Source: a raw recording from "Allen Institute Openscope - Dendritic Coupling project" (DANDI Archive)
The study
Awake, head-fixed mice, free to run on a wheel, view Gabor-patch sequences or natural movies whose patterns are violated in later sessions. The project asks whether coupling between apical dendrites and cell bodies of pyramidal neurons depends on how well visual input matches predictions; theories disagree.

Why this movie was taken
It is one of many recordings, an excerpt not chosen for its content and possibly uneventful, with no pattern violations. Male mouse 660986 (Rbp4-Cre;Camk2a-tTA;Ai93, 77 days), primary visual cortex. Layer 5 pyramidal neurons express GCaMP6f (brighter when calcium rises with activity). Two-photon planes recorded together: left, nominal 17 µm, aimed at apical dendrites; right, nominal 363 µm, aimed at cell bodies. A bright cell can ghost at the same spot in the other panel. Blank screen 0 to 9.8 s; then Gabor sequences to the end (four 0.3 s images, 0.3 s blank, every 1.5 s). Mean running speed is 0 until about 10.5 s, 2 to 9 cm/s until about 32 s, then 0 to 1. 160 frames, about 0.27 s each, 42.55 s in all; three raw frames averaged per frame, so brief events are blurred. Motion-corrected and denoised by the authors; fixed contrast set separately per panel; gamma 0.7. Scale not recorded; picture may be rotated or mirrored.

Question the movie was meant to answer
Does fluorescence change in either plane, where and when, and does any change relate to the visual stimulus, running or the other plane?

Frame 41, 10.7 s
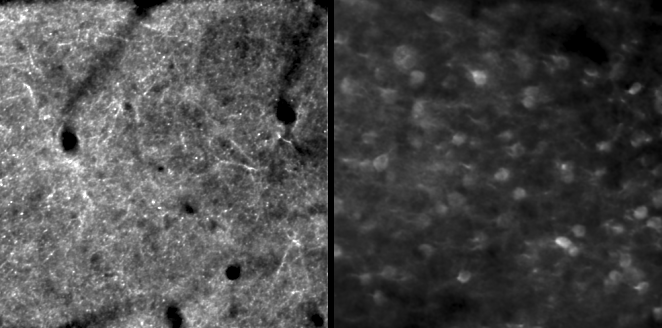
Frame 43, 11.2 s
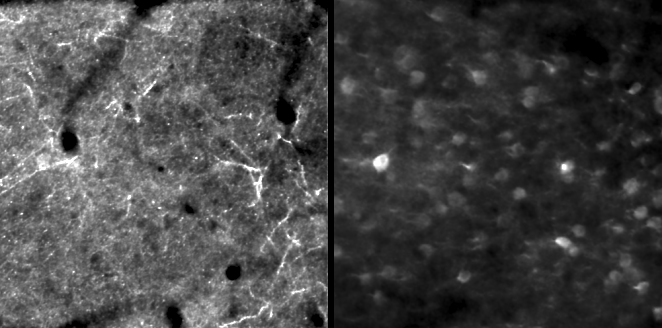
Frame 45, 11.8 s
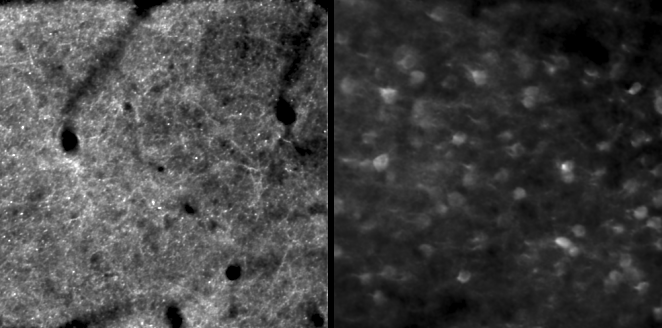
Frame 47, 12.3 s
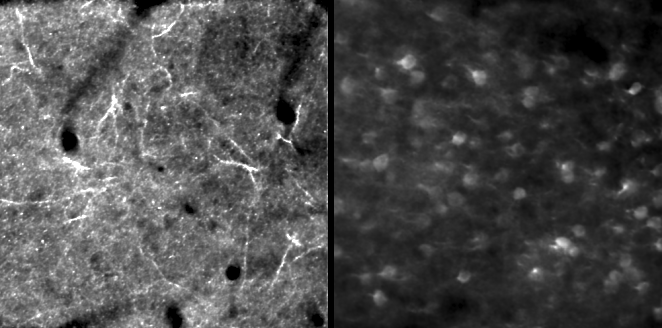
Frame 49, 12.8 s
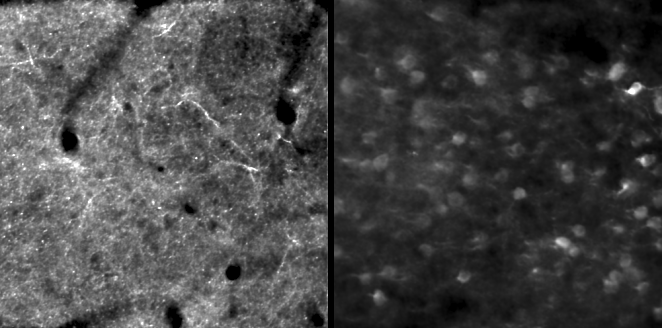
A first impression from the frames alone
The first two Gabor sequences recruit the tufts far more widely than any later one, although running continues. Seen: branches light across most of the plane at 11.2 and 12.3 s, partly the same ones. By the third sequence fewer light, and later events are mostly single arbors or small groups. Inference: rapid adaptation to a repeating stimulus, a novelty or surprise signal at the change from blank to Gabors, or an arousal transient at run onset. This bears on the project's prediction question but is one onset, with running beginning within a second.

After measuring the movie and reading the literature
First Gabor images light most tufts, then fewer
In one mouse, when patterned images replaced a blank screen, the upper dendrites of deep-layer visual neurons lit up widely during the first two image sequences and about two to three times less in the next three, but running began at almost the same moment and two other mice did not show the same pattern, so the cause is unknown.

The tests that could name the cause (many onsets, separate run onsets, fine speed, pupil) cannot be run on this excerpt, and the cross-mouse test came out against a general effect: 1 of 3 blank-to-Gabor movies shows the pattern.

Deep-layer pyramidal neurons send tufts to the cortical surface, where feedback and arousal-related inputs arrive. The first reader saw these tufts light widely in the first two Gabor sequences and less later. In this movie the pixels confirm it. Active tuft area was 2.45 % and 1.67 % in sequences 1 and 2, then 0.76-0.96 % in sequences 3-5 and mostly under 0.5 % after, against 0.06-0.59 % on the blank. Sequences 1 and 2 are the two largest of 22 at all twelve thresholds, 1.8-3.2 and 1.4-1.8 times the best later one.

The two waves are separate, with near silence at 11.7 s, and about half of the second wave's pixels had lit in the first; hardly any sequence 3-5 pixels had. The field did not shift; texture dips slightly around both waves, so a brief focus change is not excluded, but 21 of 40 components lit again later. Averaging could blur events but would not by itself put the largest two first.

Why is untested. The plane brightened at 9.8-10.1 s, with the images, before tuft area jumped at 10.9 s, and then followed the 1.5 s sequence period. That suggests visual drive, though some screen light may contribute. That the branch waves are visual is inferred from similar timing in two sequences; later tuft peaks are only weakly phase locked. Running began within a second, known only as 2.1 s means, and brightness fell when running stopped although images continued.

Against: a running L5 mouse had 0.01 % in sequence 1, then a burst in sequences 2-3, and blank windows as large as sequence 2. A resting L2/3 mouse responded at onset below its own blank maximum, and most in a window overlapping a later run bout. A resting L5 mouse burst with no transition in the clip. Wide bursts therefore do not need a transition.

The soma plane declines less (0.66-0.85 against 0.28-0.47 for tufts), but planes are not matched by cell.

The nearest opened paper, on the sister dataset, describes distinct transients at gray-to-Gabor onset; visual stimulation and running both raise L5 tuft activity. What is left as new is one mouse's fall in recruited tuft area after two sequences. An onset response that declines, boosted by arousal, is my best guess at about 45 %.

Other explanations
1. Locomotion/arousal transient alone (about 28 %). For: run onset within a second; in other3 the largest tuft window overlaps a run bout in ongoing Gabors and exceeds the Gabor onset at rest. Against: brightening at 9.8-10.1 s; two waves about 1.35 s apart at a similar sequence phase; the other3 case is L2/3, few arbors, one wave.
2. Chance clustering of spontaneous multi-arbor bursts (about 20 %). For: bursts in other2's blank as large as one of its Gabor waves, and in other4 without a transition. Against: the two largest of 22 sequences are the first two (1/231 if sequences were exchangeable, which they are not), and both exceed this movie's blank maximum of 0.64 %.
3. Novelty or surprise beyond ordinary adaptation (about 4 %). No changed or repeated onset; two other onsets fail.
4. Focus change, motion, light leak or ghosts (about 3 %). Shift, texture and reactivation of 21 of 40 components speak against it for the branches; brief focus change and partial leak not excluded. Ghosts are compact blobs at soma positions, mostly after 13 s.

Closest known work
Nearest: PMC10192216 (Gillon 2023, passages opened), sister OpenScope dataset, same Rbp4/Cux2 lines and A-B-C-D-G Gabor sequences. Text and Fig. 9a caption: mean dF/F across ROIs at grayscreen-to-Gabor onset shows distinct transients. Same: the blank-to-Gabor onset response. Left as new: only the area recruited per sequence and its fall after two, in one mouse. I could not see the figure, or whether it already shows a decline.
PMC6974354 (Francioni 2019, passages opened): visual stimulation and locomotion both raise L5 tuft activity in V1 (significant main effects, no interaction); tuft transients are widespread. Differs: gratings, sparse cells; no decline over first presentations in the passages read.
PMC10860604 (Gillon 2024, passages opened): L5 distal dendrites and somata, pattern violations over days and early versus late session thirds, not the first seconds.
PMC6565743 (passages opened): about a third of barrel-cortex L2/3 and L5 neurons rise at run onset, for seconds; cell bodies.
PMC9905016 (passages opened): sound-evoked V1 activity explained by evoked movements; the same kind of confound.
PMC9981605 (passages opened): adaptation and expectation in V1 neurons.
PMC8812573 (Homann 2022; not in the open collection): a lead by title only.

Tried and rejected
Rejected: sustained xy shift or lost focus after 12.8 s; threshold choice; uniform light leak as the sole source of the onset brightening. Came out against the reading: repeat in other onset movies; strong phase locking of later tuft peaks. Display and excerpt: averaging three raw frames blurs events to about 0.27 s and may merge or weaken brief ones, but could not by itself put the two largest windows first; effects of the authors' denoising were not testable; the black clip makes gain correction approximate; the excerpt starts at raw frame 202, about 18 s into the recording, and holds one onset, so it limits generality. One script failed on a library argument and was rerun. Assigning branches to neurons or somata was not attempted.

